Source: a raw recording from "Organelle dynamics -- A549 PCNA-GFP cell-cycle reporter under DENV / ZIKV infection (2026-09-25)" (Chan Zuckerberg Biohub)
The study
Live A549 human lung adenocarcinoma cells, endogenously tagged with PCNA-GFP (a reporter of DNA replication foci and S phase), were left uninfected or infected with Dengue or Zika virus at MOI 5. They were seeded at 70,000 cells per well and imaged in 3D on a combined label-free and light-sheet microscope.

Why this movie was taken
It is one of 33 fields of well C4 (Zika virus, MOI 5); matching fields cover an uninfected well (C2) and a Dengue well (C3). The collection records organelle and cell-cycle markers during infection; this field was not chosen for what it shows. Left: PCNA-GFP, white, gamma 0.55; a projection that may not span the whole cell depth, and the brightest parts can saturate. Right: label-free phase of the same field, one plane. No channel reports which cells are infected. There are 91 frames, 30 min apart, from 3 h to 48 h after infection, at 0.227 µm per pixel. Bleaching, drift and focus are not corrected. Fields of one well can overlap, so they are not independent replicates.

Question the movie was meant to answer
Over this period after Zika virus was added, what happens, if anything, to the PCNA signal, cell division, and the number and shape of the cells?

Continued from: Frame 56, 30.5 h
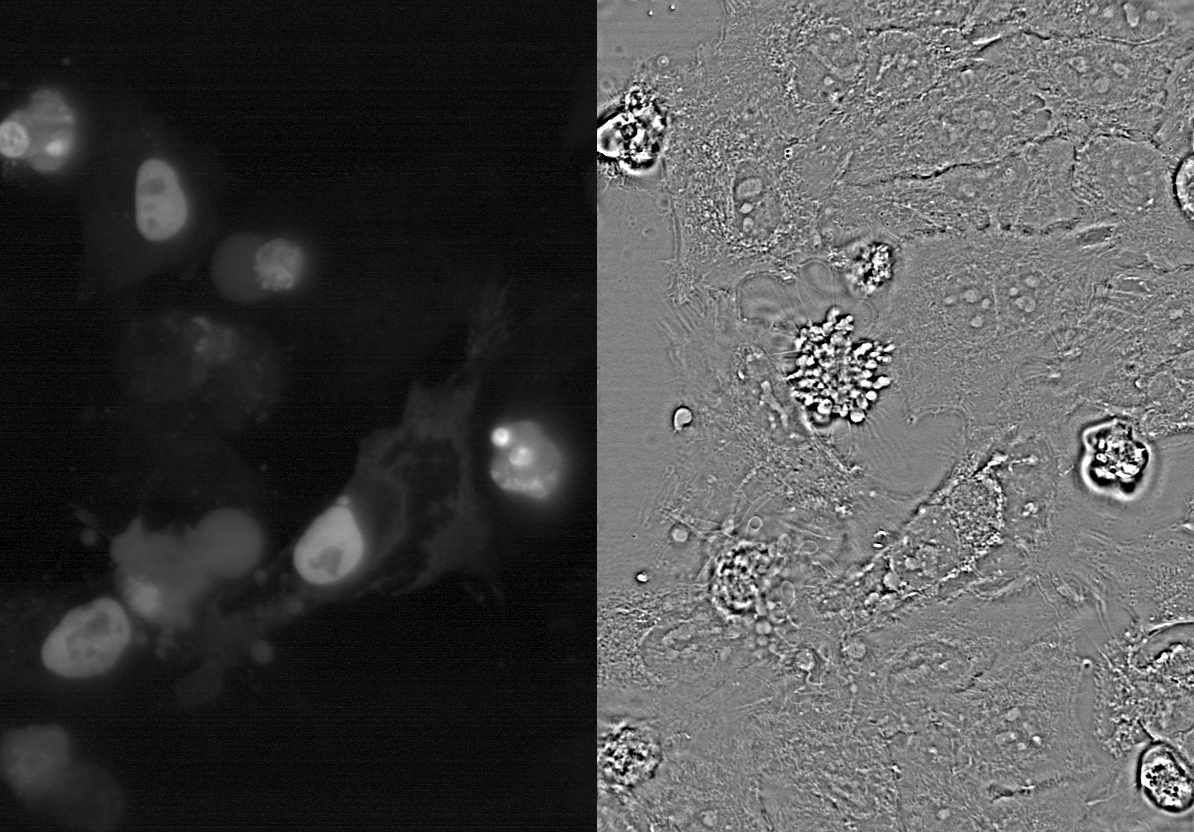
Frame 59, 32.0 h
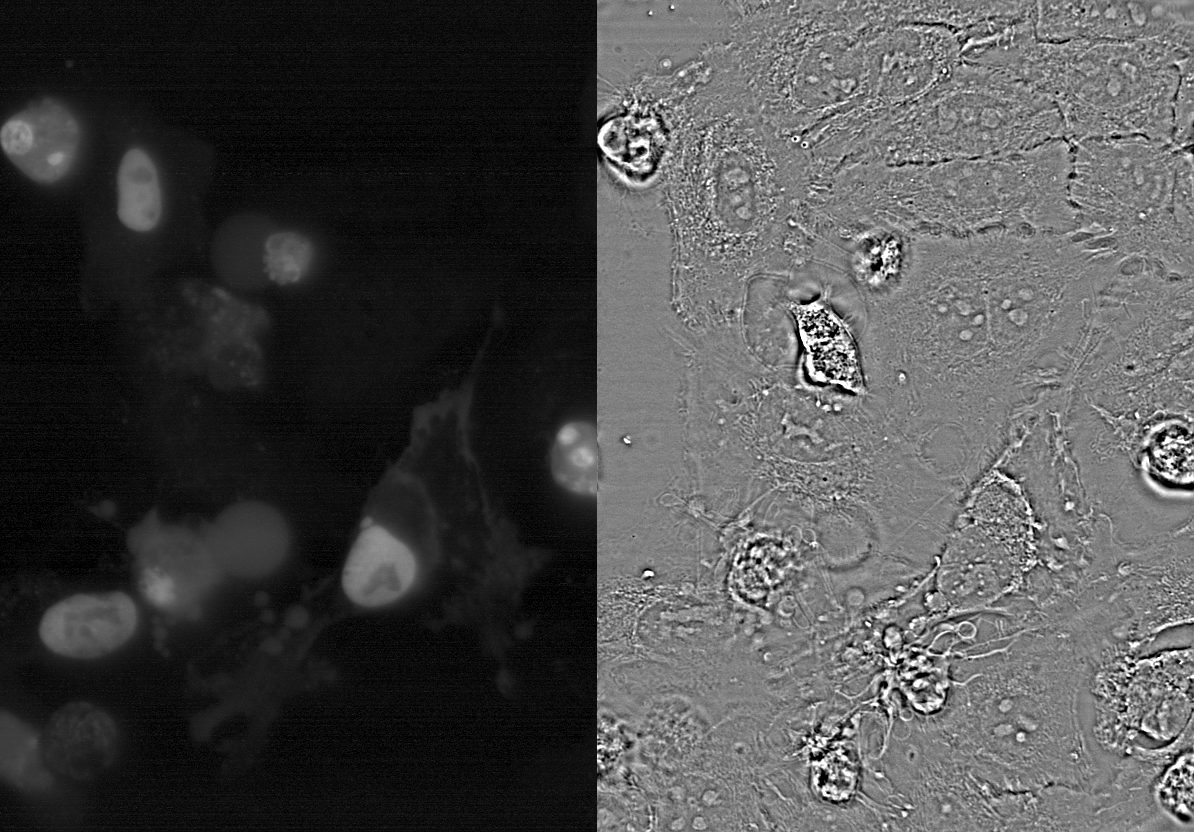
Death accelerates among the GFP-poor cells. Two neighbours in the lower sheet are still flat at 31.0 h, but by 31.5 h both have collapsed into blebbed clumps, and the larger trails long, branching fibres that curl by 32.0 h. These may be retraction fibres or apoptotic membrane protrusions, and such abrupt contraction fits ROCK-driven apoptosis better than mitotic rounding. The blebbed upper cell shrinks to a dense, angular body by 31.5 h and leaves no flat daughters, strengthening its apoptotic reading. These deaths weaken GFP-dependent light damage as a general explanation, but do not prove Zika killed these cells.

The older daughter remains foci-free about 23.5 h after division. Its nucleus stays flattened against a PCNA-poor zone, now rimmed by faint cytoplasmic PCNA, while its arms thin into strands. Cytoplasmic withdrawal preceded collapse in the G2-like cell, so it may be failing. Two other PCNA-bright nuclei also remain smooth, without visible S phase. The rounded cell at the far margin disappears by 31.5 h, possibly after mitotic exit; otherwise no division is evident.

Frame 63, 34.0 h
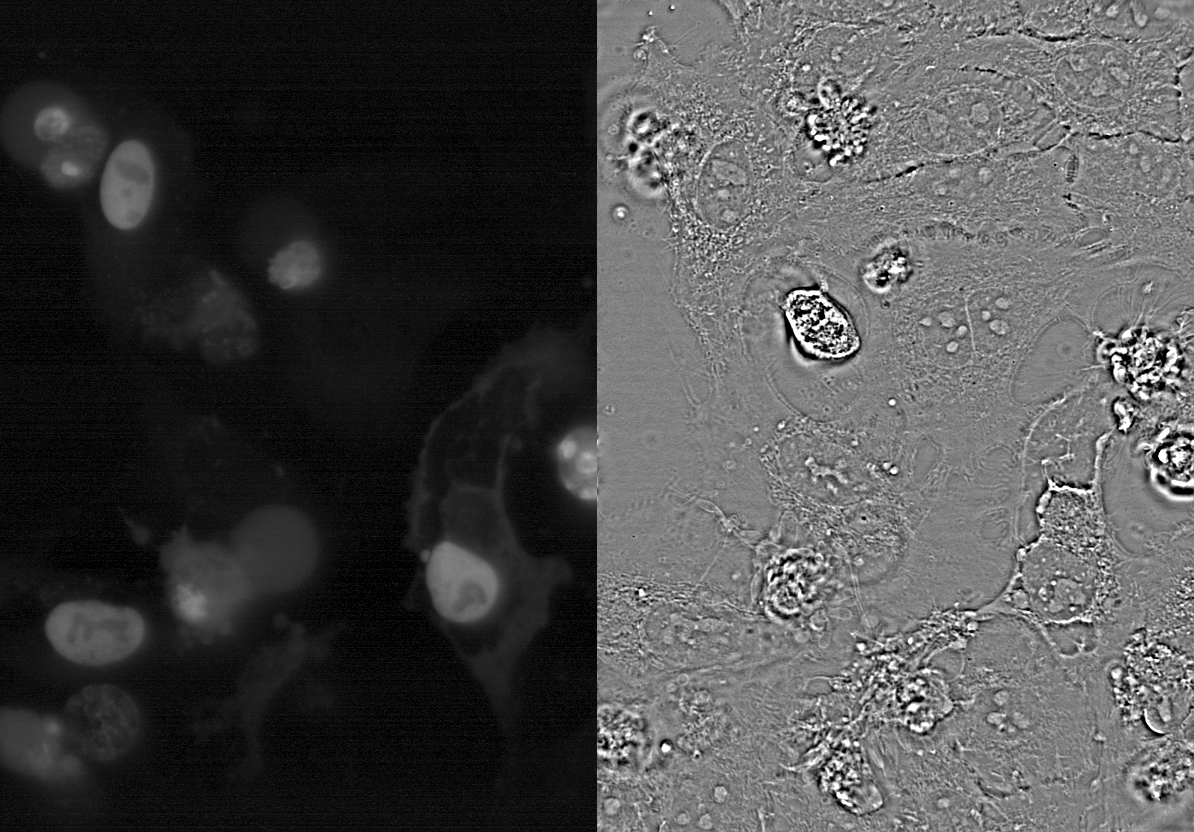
Apoptosis-like death continues through the GFP-poor sheet, while the surviving older daughter proves more vigorous than I suggested at 32.0 h. A cell ahead of that daughter collapses into a cluster of blebs by 33.0 h. In the upper sheet, one of two neighbours is flat at 33.0 h, contracts onto retraction fibres by 33.5 h and is a blebbed ball by 34.0 h. Each collapse takes one frame or less, as expected of rapid actomyosin contraction, and no division is evident.

The daughter migrates toward the freshly vacated space and fans out a new lamella, so its thinning arms were probably remodelling rather than failing. Its rear protrusion stretches and nearly loses PCNA continuity. The nucleus remains foci-free 25.5 h after division, with its PCNA-poor zone and micronucleus-like body; that zone has not caused collapse in at least 5 h, so it does not predict prompt death.

The PCNA-bright corpse beside the upper intact nucleus balloons by 34.0 h while dense globules persist, consistent with secondary necrosis.

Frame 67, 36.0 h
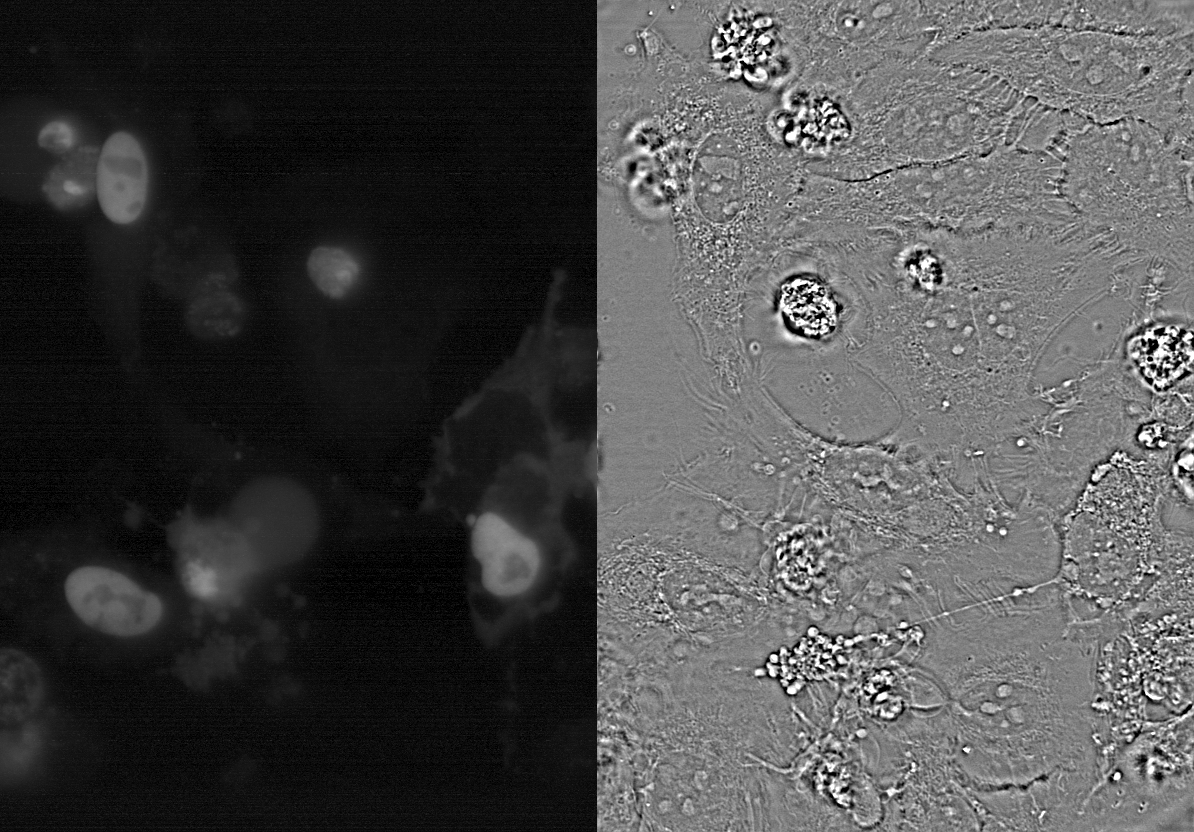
The surviving older daughter is migrating with front-rear polarity rather than dying. It maintains a broad leading lamella with a long spike, probably actin-driven, while the trailing protrusion shortens, leaving only faint PCNA traces by 36.0 h. A straight tether running to nearby debris thins and becomes beaded, as a membrane strand would under tension. The nucleus advances with the body and, by 36.0 h, is more sharply indented near the persistent PCNA-poor zone. It remains foci-free 27.5 h after division and keeps its micronucleus-like body, favouring prolonged G1 or arrest.

Around it, death continues. A new blebbed body appears at the top margin at 34.5 h, though it may have moved in rather than collapsed there. The debris below the tether tightens into grape-like vesicles, probably late apoptotic fragmentation. The compact upper PCNA-bright corpse no longer shows its dim halo but keeps a dense core; soluble PCNA may have leaked, or the balloon may have turned behind the core.

The other two bright, intact nuclei remain smooth, and no cell divides. Zika's role is still unproven.

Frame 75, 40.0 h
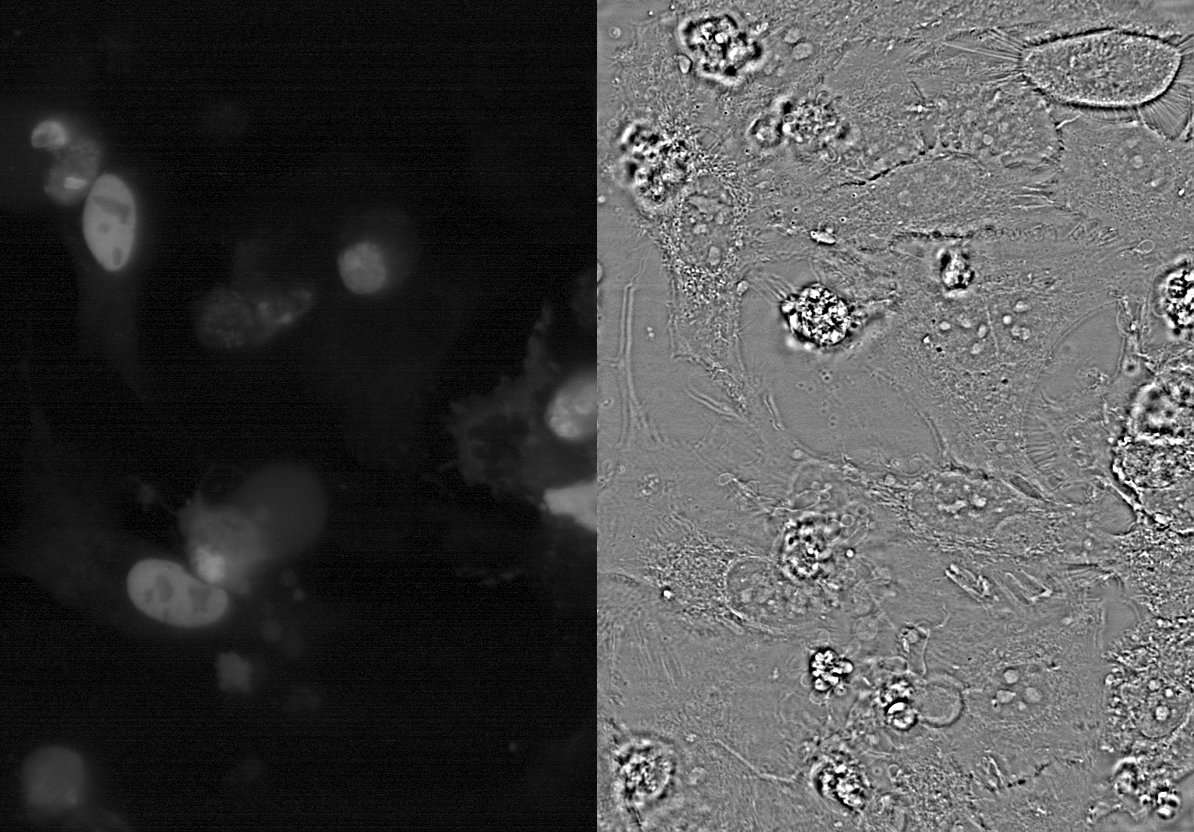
Division continues in the GFP-poor sheet despite the surrounding deaths. Beside an upper corpse, one cell is drawn up on retraction fibres at 37.5 h, with what look like two parallel chromosome bands, probably anaphase; by 38.0 h the area is flat again, without a blebbed body, consistent with mitotic exit. At 40.0 h a cell at the upper edge contracts into a smooth lens without a clear nucleus, probably in mitosis. The absence of division since about 32 h was therefore not a population-wide arrest; cells differ in infection, stress or cycle state.

The migrating daughter loses its tether by 36.5 h, and the debris at its far end has recoiled into a compact clump, as released tension predicts. Its nucleus, foci-free where visible, moves to the field edge while its spiky lamella shrinks, so it may be reversing direction. A second PCNA-bright body comes into view beside it from about 38.5 h, its signal folded into large clumps and matched by dense, refractile material in phase, so it is more likely a corpse drifting in than an S-phase neighbour. The other two bright nuclei stay smooth, and the lower one migrates up against the ballooned corpse.

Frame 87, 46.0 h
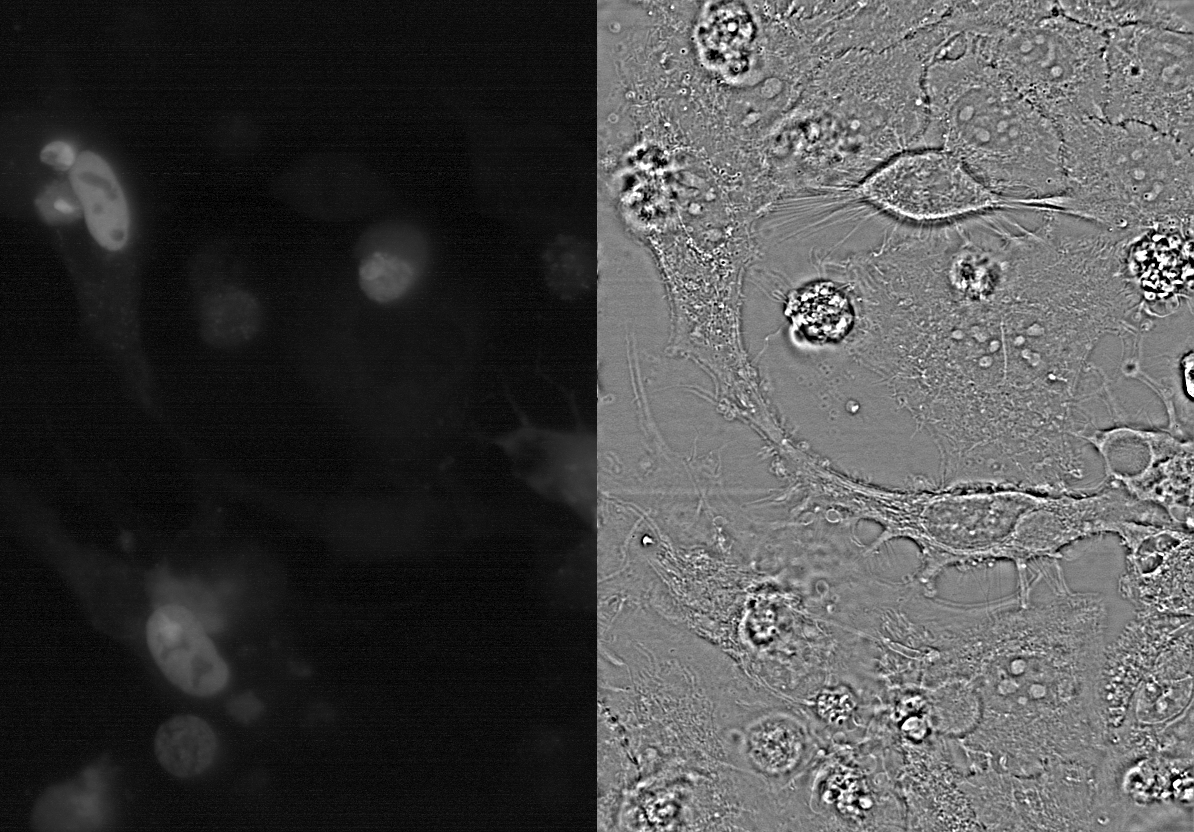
The GFP-poor sheet is still dividing and also remodelling mechanically, while the long-surviving older daughter probably dies. The lens-shaped cell at the sheet's upper edge has become two flattening daughters with a new border between them by 40.5 h, confirming its mitosis. By 46.0 h another sheet cell draws up from flat onto retraction fibres, probably entering mitosis.

A third cell contracts differently. Between 43.0 and 44.0 h it pulls into a spindle, its margins bowing between anchored points and arms that reach its neighbours, but it keeps a nuclear outline through 46.0 h without blebbing. Actomyosin tension with partial loss of adhesion fits better than mitosis or apoptosis.

The migrating daughter is still spread at 43.0 h, but by 43.5 h its lamella is gone and its body is a dense, blebbed mass with diffuse PCNA on radiating retraction fibres. By 45.0 h a phase-pale, PCNA-containing balloon bulges from it, and no flat daughters follow. This repeats the sequence of the earlier deaths and argues against mitosis, as does the lack of any S phase seen since its birth at 8.5 h. The body is partly outside the field, so some doubt remains.

The other two bright nuclei remain intact and foci-free, consistent with prolonged G1 or arrest, while the lower corpse's PCNA balloon fades. Survivors thus persist late, though their infection status is unknown.

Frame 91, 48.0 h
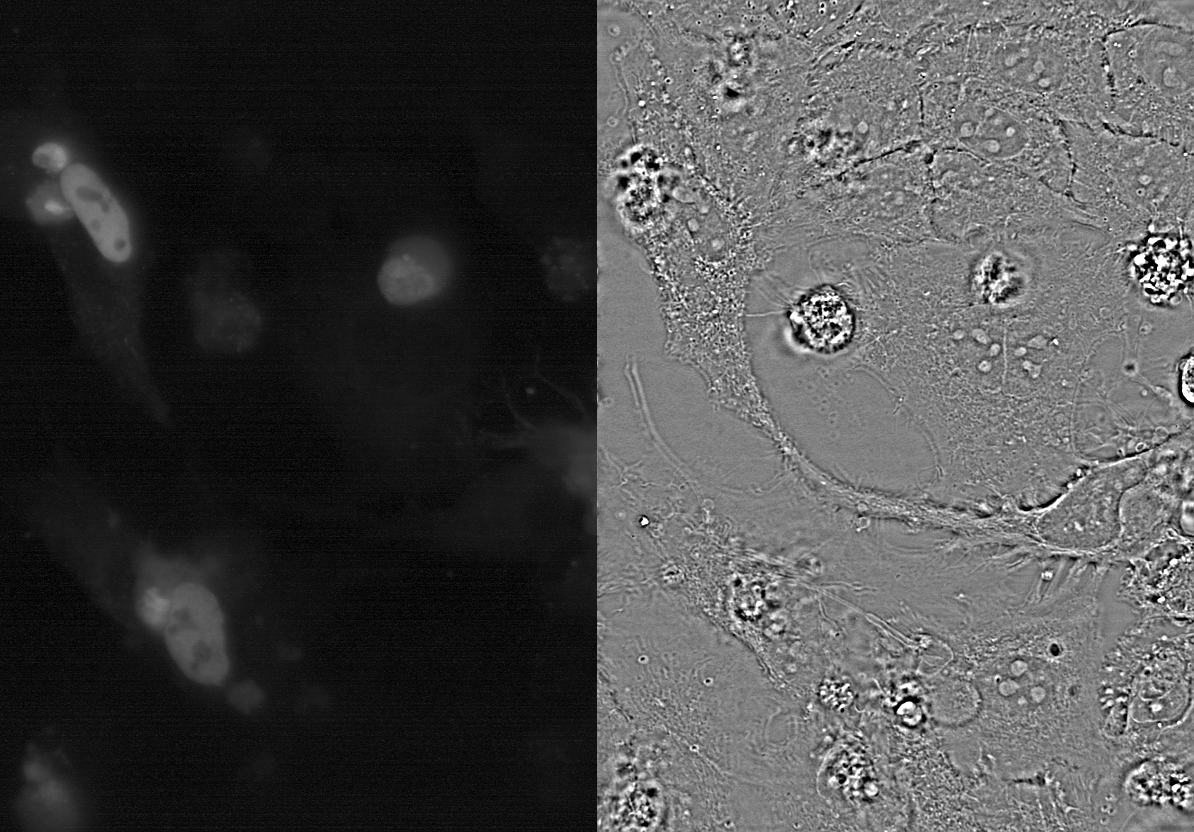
The GFP-poor sheet completes another division near the end of the movie, confirming the mitosis suspected at 46.0 h. The drawn-up cell, whose faint PCNA fills its body as expected after envelope breakdown, becomes two rounded daughters by 46.5 h, probably late in cytokinesis. By 47.0 h they have flattened into the sheet, so adhesion and spreading recover within about 30 min.

The spindle-shaped cell shifts its nucleus toward its neighbours, shedding many side attachments while keeping a long trailing arm; this favours migration under tension over death. A granular PCNA-bearing corpse disappears by 46.5 h, and another drifts through briefly, so corpse counts would underestimate deaths.

The two bright nuclei remain foci-free, while the collapsed edge daughter neither re-spreads nor yields flat daughters, further favouring its death. Overall, early S phase and division gave way to many deaths from about 20 h, with surviving, dividing cells persisting to 48 h. Uninfected fields on the same schedule keep replicating and show far fewer corpses through the middle of the period, so Zika may well contribute; attributing any one death still requires infection status.

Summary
PCNA clamps polymerases at replication forks, so the tag gathers into foci in S phase, evens out in G2 and floods the cell when the nuclear envelope breaks down. Early on, this cycle ran normally: a cell entered S phase at 4.5 h, followed S phases lasted at least 8.5 h to about 13 h, and tagged cells entered mitosis at 7.5, 14.0 and 16.5 h. The first two divided; the third's outcome was unresolved.

From 19.5 h, tagged cells collapsed into blebbed bodies, four by 23 h, probably by apoptosis. Some later ballooned and faded, consistent with secondary necrosis. GFP-poor cells clearly joined from about 30 h. Deaths followed division, completed S phase and long foci-free intervals, so no single cycle stage explains them. The last older daughter collapsed by 43.5 h, probably dying too.

Survivors persisted. GFP-poor cells still divided, at about 37.5, 40.5 and 46–47 h, while two tagged nuclei stayed intact and foci-free to 48 h. Zika replicates in cytoplasm, so any effect on PCNA would be indirect.

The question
Partly answered. PCNA foci are plentiful at 3 h and 12.5 h, but after about 20.5 h no tagged nucleus here shows a clear S phase, only a few small puncta in one G2-like nucleus; PCNA then lies in smooth nuclei, globules or balloons (23, 32 h). Two other Zika fields keep S-phase foci to about 27–30 h, whereas three uninfected fields still show them at 39–48 h. Division slows, with none clear at about 32–37 h, but never stops for good. The sheet nearly fills the field by 23 h, then deaths reopen gaps by 48 h; cells entering, leaving or drifting prevent a true count. Flat cells become blebbed balls, and a few survivors elongate. At 33 h, clumped refractile bodies cover about 7–10% of three Zika fields but 1–3% of three uninfected ones on the same schedule, which points to infection rather than imaging alone. This is an association between single wells, with infection unmarked, and wild-type A549 monolayers resisted low-dose Zika in other work (PMC7349056), so cause is not settled.

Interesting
1. PCNA-poor areas lay beside several nuclei from about 17 h. The clearest, at 20.5–21 h, was about 10 µm across and 40% dimmer than nearby cytoplasm. Most such cells died, but the migrating daughter kept one about 15 h before collapsing. Flaviviruses gather ER into perinuclear compartments of this size (PMC10754076); packed organelles or a vacuole also fit, and uninfected daughters show shallower areas. The zone is fairly certain, its identity not. Test: stain NS3, dsRNA and ER in the same cells, with mock controls.

2. PCNA returned to daughter nuclei slowly after the 14–15 h division: about 1.7–2 times the cytoplasmic level at 18 h, against 2.7 within an hour for the 8.5 h daughters. One slow daughter collapsed by 20.5 h, its sister by 23 h. Uninfected daughters can be as slow, so normal variation is the simplest reading. Test: an NLS reporter and nucleoporin staining in many infected and mock divisions.

3. One older daughter remained foci-free for at least 27.5 h after division while extruding a PCNA-retaining nuclear lobe and migrating. This suggests prolonged G1 or arrest. An uninfected cell also showed no foci for about 31 h, and lobed nuclei occur there too, so neither feature is specific to Zika. Confidence is moderate for non-replication, low for cause. Test: EdU, p21, lamin and DNA staining with infection status.

